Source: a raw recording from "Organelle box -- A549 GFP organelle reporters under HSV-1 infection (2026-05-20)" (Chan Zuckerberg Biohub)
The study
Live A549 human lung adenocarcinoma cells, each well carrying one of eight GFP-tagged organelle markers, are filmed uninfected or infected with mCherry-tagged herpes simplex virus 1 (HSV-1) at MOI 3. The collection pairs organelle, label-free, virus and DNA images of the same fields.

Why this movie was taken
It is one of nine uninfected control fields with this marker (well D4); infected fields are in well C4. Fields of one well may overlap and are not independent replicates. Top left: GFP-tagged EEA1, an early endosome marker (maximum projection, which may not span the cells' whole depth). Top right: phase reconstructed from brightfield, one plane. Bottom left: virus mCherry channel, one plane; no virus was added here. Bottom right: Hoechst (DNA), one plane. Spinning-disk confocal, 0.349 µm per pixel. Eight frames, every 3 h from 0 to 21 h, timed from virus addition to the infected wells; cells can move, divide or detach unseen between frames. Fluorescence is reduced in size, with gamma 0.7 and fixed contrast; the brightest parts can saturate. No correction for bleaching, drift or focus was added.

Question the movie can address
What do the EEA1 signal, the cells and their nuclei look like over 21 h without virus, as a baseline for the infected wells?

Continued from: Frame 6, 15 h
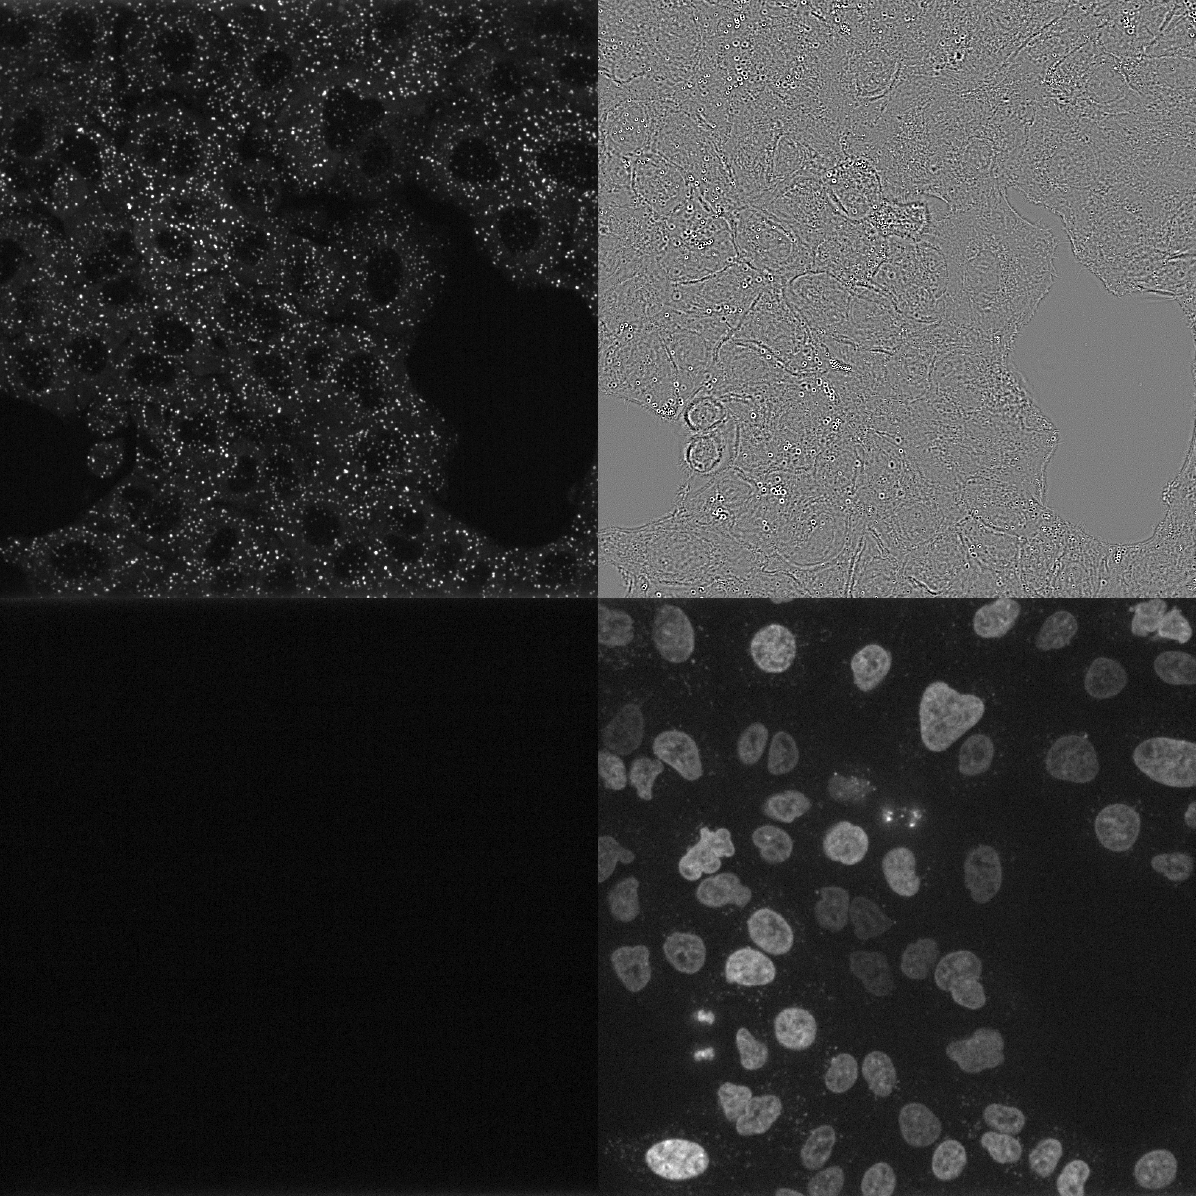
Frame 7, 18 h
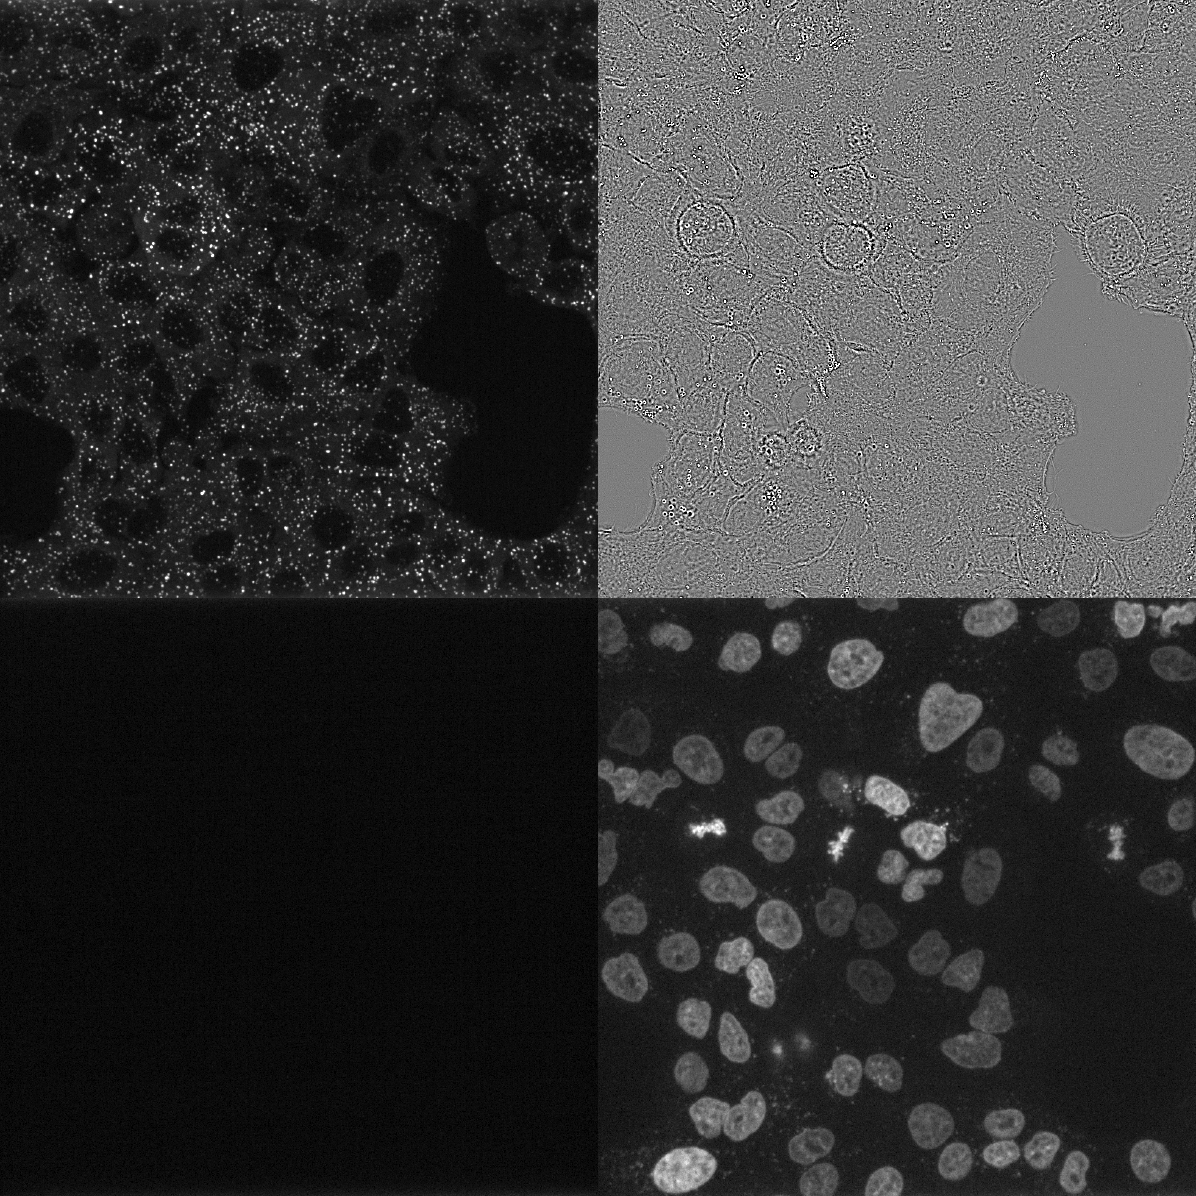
The uninfected sheet is in a burst of mitosis, with three cells at metaphase. Each has rounded up around a dense, narrow chromatin plate as the spindle aligns its chromosomes. Interphase nuclei lay at or near each site at 15 h: one lobed, the others round. An irregular nucleus can therefore still enter mitosis, so shape alone does not mark a cell as sick. EEA1 puncta persist in all three at about the density each cell had at 15 h, roughly 4 to 8 per 100 µm². Two look sparser than their neighbours but already were, so the 6 h thinning is not a constant feature of mitosis.

The telophase sisters by the left opening have flattened into two interphase cells, confirming division, and that opening has shrunk by about a third. In mid-sheet, two small rounded, granular bodies with blurred Hoechst replace a round nucleus, either late mitosis above the plane or death.

Where the contracted granular cell lay, two bright interphase nuclei now sit about 20 µm apart with Hoechst specks nearby. Together they carry about as much Hoechst as the single speck-flanked nucleus did at 12 h, and nearby nuclei have their own continuations, so division is now much likelier than death. Bright EEA1 puncta surround a nearby nuclear pair, apparently descended from a cell already EEA1-rich at 0 h. The virus channel stays empty.

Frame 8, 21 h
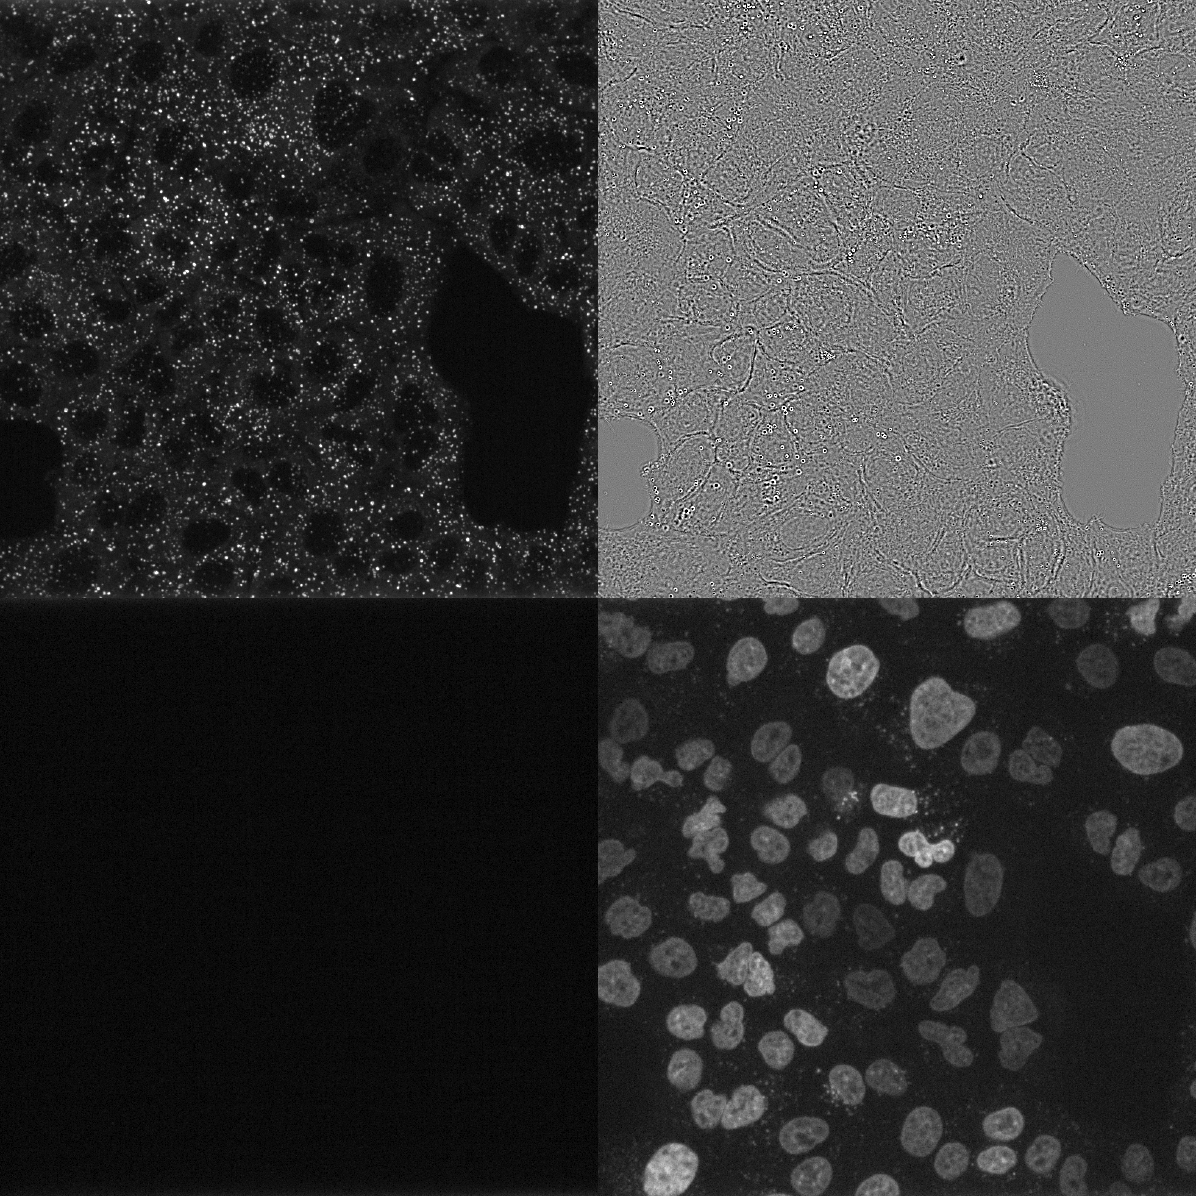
The mitotic burst has ended with all three metaphase cells divided: each chromatin plate has given way to two interphase nuclei, and the rounded cells have flattened back into the sheet. One pair is strongly lobed, perhaps from uneven segregation or incomplete nuclear relaxation. The two small rounded bodies in mid-sheet have become interphase nuclei too, favouring late mitosis over death. Three other large nuclei have been replaced by smaller pairs, probably by divisions that began and ended unseen.

EEA1 puncta surround the new daughters at about 5 to 6 per 100 µm², so these divisions left the early endosome population largely as it was. The EEA1-rich nuclear pair still has bright puncta around it, now less clearly arranged as a ring, and another patch in the upper sheet, bright since 18 h, remains so. Such cell-to-cell differences arise without virus. Both openings have shrunk as the margins advanced.

Of the two bright, speck-flanked nuclei, one stays smooth and the other, rounded at 18 h, has become compact and three-lobed. It may be stressed, deformed or the product of uneven segregation, but death is not established. The virus channel stays empty, so the baseline is active proliferation, with no secure death and persistently punctate endosomes.

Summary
These uninfected A549 cells kept early endosomes distributed through their cytoplasm while they divided and spread. EEA1 appears as puncta over a faint haze, consistent with a membrane-bound pool and a cytosolic one. In other work, Rab5 and PI3P recruit it to tether incoming vesicles (PMC12162657).

Divisions ran throughout: telophase at 3 h, anaphase at 6 h, sisters at 15 h and three metaphases at 18 h, all divided by 21 h. Nuclei in the field rose from just under 50 to about 85, though movement across the borders contributes. Neighbours sealed most smaller gaps by 12 h and the last, at the lower left, by 18 h. The two remaining openings shrank by more than half. EEA1 puncta thinned from about 8 to 2 per 100 µm² over the 6 h anaphase cell and recovered by 9 h, but the three metaphase cells kept their earlier density.

The speck-flanked bright nucleus gave way to two compact chromatin masses at 15 h, and from 18 h two bright nuclei lie there with specks nearby, together carrying about its earlier Hoechst signal. Division, perhaps abnormal, fits better than death with clearance, but remains inferred.

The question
The movie answers the question partly. All frames show punctate EEA1 throughout the sheet and an empty virus channel. Cells spread and proliferate, as comparing 0 h with 21 h shows, and nuclei range from oval to strongly lobed. Condensed chromatin, rounding and locally sparse EEA1 occur without virus (6, 15 and 18 h), so none alone indicates infection. I see no secure cell death; the 15 h candidate is doubtful.

Detected EEA1 puncta stay near 6 per 100 µm² of cell area from 0 to 21 h, with no clear change in size, brightness or evenness. Another field of this well was equally steady, while one infected field fell from about 5 to 1. The movie does not measure absolute endosome number, cargo traffic or protein level. One field with 3 h gaps cannot give division or death rates.

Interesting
1. The speck-flanked nucleus probably divided into bright nuclei, one three-lobed at 21 h. Similar specks surround nuclei in another uninfected field and mostly do not coincide with EEA1, so dye-filled vesicles such as lysosomes are plausible; cytoplasmic DNA is the alternative. The lobes could reflect missegregation. Confidence is moderate for division and low for cause. Histone-tagged imaging every few minutes, with lamin, cGAS and lysosome staining, would test this.

2. The very bright, compact nucleus at the lower left was still intact at 21 h, but had grown from about 160 to 280 µm² in outline and become dimmer, while its cell spread from a spindle shape. It may have recovered from compression or stress as chromatin loosened, though bleaching or changed focus could contribute, and early saturation hides its first texture. Confidence is high for the change and low for recovery. Volumetric histone imaging alongside cell-spreading measurements would separate these.

3. A large nucleus in the upper sheet, lobed at 0 h, became smoother by 6 h and apparently stayed undivided to 21 h, enlarging from about 330 to 425 µm². It could belong to a polyploid or arrested cell, or simply one with a long cycle. Confidence is moderate for persistence and low for arrest. FUCCI reporters, DNA-content measurement and longer tracking would distinguish these.

